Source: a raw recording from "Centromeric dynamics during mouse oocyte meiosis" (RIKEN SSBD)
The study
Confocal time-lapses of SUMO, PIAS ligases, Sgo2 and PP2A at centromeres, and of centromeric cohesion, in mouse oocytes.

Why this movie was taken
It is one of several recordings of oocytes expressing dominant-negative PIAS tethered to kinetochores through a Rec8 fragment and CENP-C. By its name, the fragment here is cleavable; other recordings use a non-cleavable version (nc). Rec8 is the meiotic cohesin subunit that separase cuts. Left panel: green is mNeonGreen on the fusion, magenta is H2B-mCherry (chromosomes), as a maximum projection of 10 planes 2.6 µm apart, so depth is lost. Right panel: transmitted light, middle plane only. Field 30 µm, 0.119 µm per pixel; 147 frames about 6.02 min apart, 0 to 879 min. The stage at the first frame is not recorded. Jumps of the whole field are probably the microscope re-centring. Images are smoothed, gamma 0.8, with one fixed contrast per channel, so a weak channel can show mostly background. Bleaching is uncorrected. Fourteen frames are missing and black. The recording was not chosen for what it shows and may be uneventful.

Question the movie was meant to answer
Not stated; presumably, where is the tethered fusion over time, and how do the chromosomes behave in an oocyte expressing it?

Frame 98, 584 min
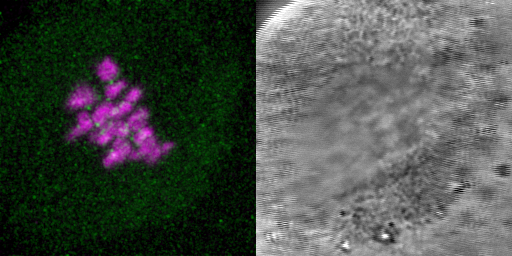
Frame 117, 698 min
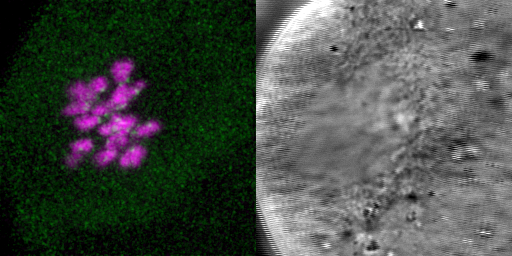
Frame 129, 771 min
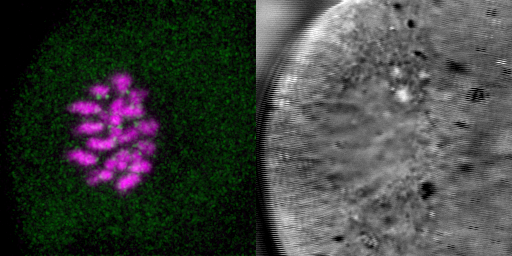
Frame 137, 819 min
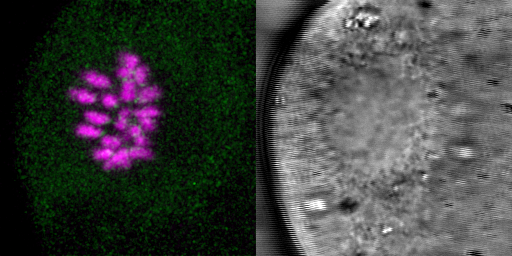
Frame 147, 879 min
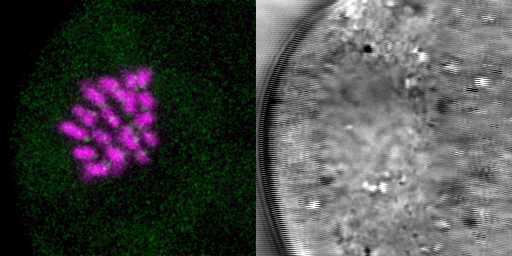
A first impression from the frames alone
Probable meiosis II chromosomes reshuffle for over six hours and never make a tight plate. Seen: the array tightens, loosens and tightens again (488-584 min). Single chromosomes then stand out and rejoin repeatedly, while its extent along the presumed axis stays about 10-11 µm to 879 min. Known: congression in meiosis II usually takes about 70 min. Inference: this looks like a steady state with continual correction, not slow progress. Error correction may be overactive, centromere tension too low, or polar ejection on long arms unbalanced. Other oocytes with the fusion align better, so the cause may be specific to this cell.

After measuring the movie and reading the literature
Slow-settling egg chromosomes, later viewed at a slant
In one mouse egg the second-division chromosomes moved about for roughly four hours and then settled; that they still look spread at the end may be because the spindle turned towards the viewer, which this flattened movie cannot prove.

After its first division a mouse egg lines up its chromosomes on a second spindle and waits. The first reader saw that in this egg they remain spread and inferred endless correction. What cannot be settled comes first: the movie is a maximum projection, so a tilted flat plate and a scattered array can look alike; and no egg without the fusion protein is available, so no cause can be assigned.

Seen, in this one egg: the array never narrows to a band (short side 9.6-9.9 µm). But it does settle. Successive frames, rigidly matched, grow more alike, from 0.80 to 0.91, and a brightness control leaves this unchanged. Chromosomes leave and rejoin the array up to frame 111, not later. Endless reshuffling is therefore not supported, although motion has not stopped.

I first read the whole period as a tilted plate; a further test changed that. At frames 94-117 the rod-shaped chromosomes are long in projection, so the spindle axis was probably near the image plane and the spread real. Later the rods shorten (1.55-1.67 to 1.31 µm), the clear zone becomes round (1.46 to 1.08) and more chromosomes are resolved, while size stays constant. The simplest account is slow congression followed by a turn of the spindle towards the viewer.

Sister eggs give mixed support. Of 4 usable, 3 began open; 2 of these later narrowed to a band and 1 (L28) did not; the fourth (L55) was already a plate. Rods lengthened with narrowing, as a turning plate requires, in mut_L24 but not in L37. Also against tilt: isolated rods here are longer than in L28 or L37, fibre-like streaks lie in-plane at frames 124-129, late rods are as long as those in edge-on bands, and clear-zone shape misreads mut_L24. In simulation a plate at 45° fits the late frames, but so does one with 3-5 µm of scatter. The late tilt is about 55% likely; real incomplete alignment to the end remains about 30%.

The nearest paper opened, PMC6680117, gives 70 ± 20 min for normal congression. Here visible rearrangement lasts about 4 h, by a looser criterion. That delay, in one egg, is all that is left as new, and its cause is untested: the fusion, imaging or variation. Projection could have produced the lasting spread; it is less likely to have produced the outliers. The probable source, Ding et al. 2018, could not be read.

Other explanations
(a) Incomplete alignment to the end, chromosomes settled but scattered by 3-5 µm along the axis of a partly tilted spindle. For: simulations at 30-45° with such scatter fit as well as flat plates; long isolated rods. Against: peaks rise to 18-20, outliers cease. About 30%, not excluded.
(b) Endless correction at a steady state (first reader). Against: correlation rises, detached chromosomes end after frame 111. For: extent does not shrink; some motion remains. About 12%. Aurora overactivity, low tension and polar ejection are all untested.
(c) Flat tilted plate during the whole period. Against: long rods and real outliers at frames 94-117. About 10%.
(d) Partial loss of sister cohesion, expected by design. Peak medians stay at or below 20, maximum 22 (L28 maximum 24), against 40 for complete loss; overlapping chromatids could be missed. A few single chromatids are not excluded; about 10%.
(e) Display, bleaching or drift: brightness control negative, red signal rises, rigid matching removes drift. Rejected for the settling.
Rivals overlap, so the figures do not sum to 100%.

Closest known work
Nearest opened: PMC6680117, 3D tracking in normal mouse meiosis II. Congression takes 70 ± 20 min; distant chromosomes reach 15 µm; at metaphase II centromeres lie at most 1.9 ± 0.6 µm from the equator. Same: open array with outliers, then settling. Different, and all that is left as new: about 4 h of visible rearrangement in one oocyte with tethered dominant-negative PIAS, by a looser criterion and without depth.
PMC11442388 (opened): Aurora B/C or haspin inhibition misaligns metaphase II chromosomes; no such inhibition here.
PMC12436617 (opened): cites Ding 2018 for SUMO and PIAS in keeping cohesion after anaphase I.
PMC8448345 (abstract only): metaphase II spindle lies parallel to the cortex, which permits an axis along depth at the side of the egg.
PMC11496499 (abstract only): Aurora B SUMO-site mutation disrupts alignment in oocytes.

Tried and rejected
A tilted plate for the whole period (my first conclusion): withdrawn after the rod-length test, which shows long rods at frames 94-117. Clear-zone shape as an independent tilt measure: inconsistent in mut_L24 and L37, so weak. Covered area: did not separate simulated models. First simulation with a 10 µm disc: too small, repeated at 11.5 and 12.5 µm. Detached-object counts between oocytes: L28, L37 and early mut_L24 may include the polar body, so not compared. Single-chromosome tracking: not attempted at 6-min spacing in projection.

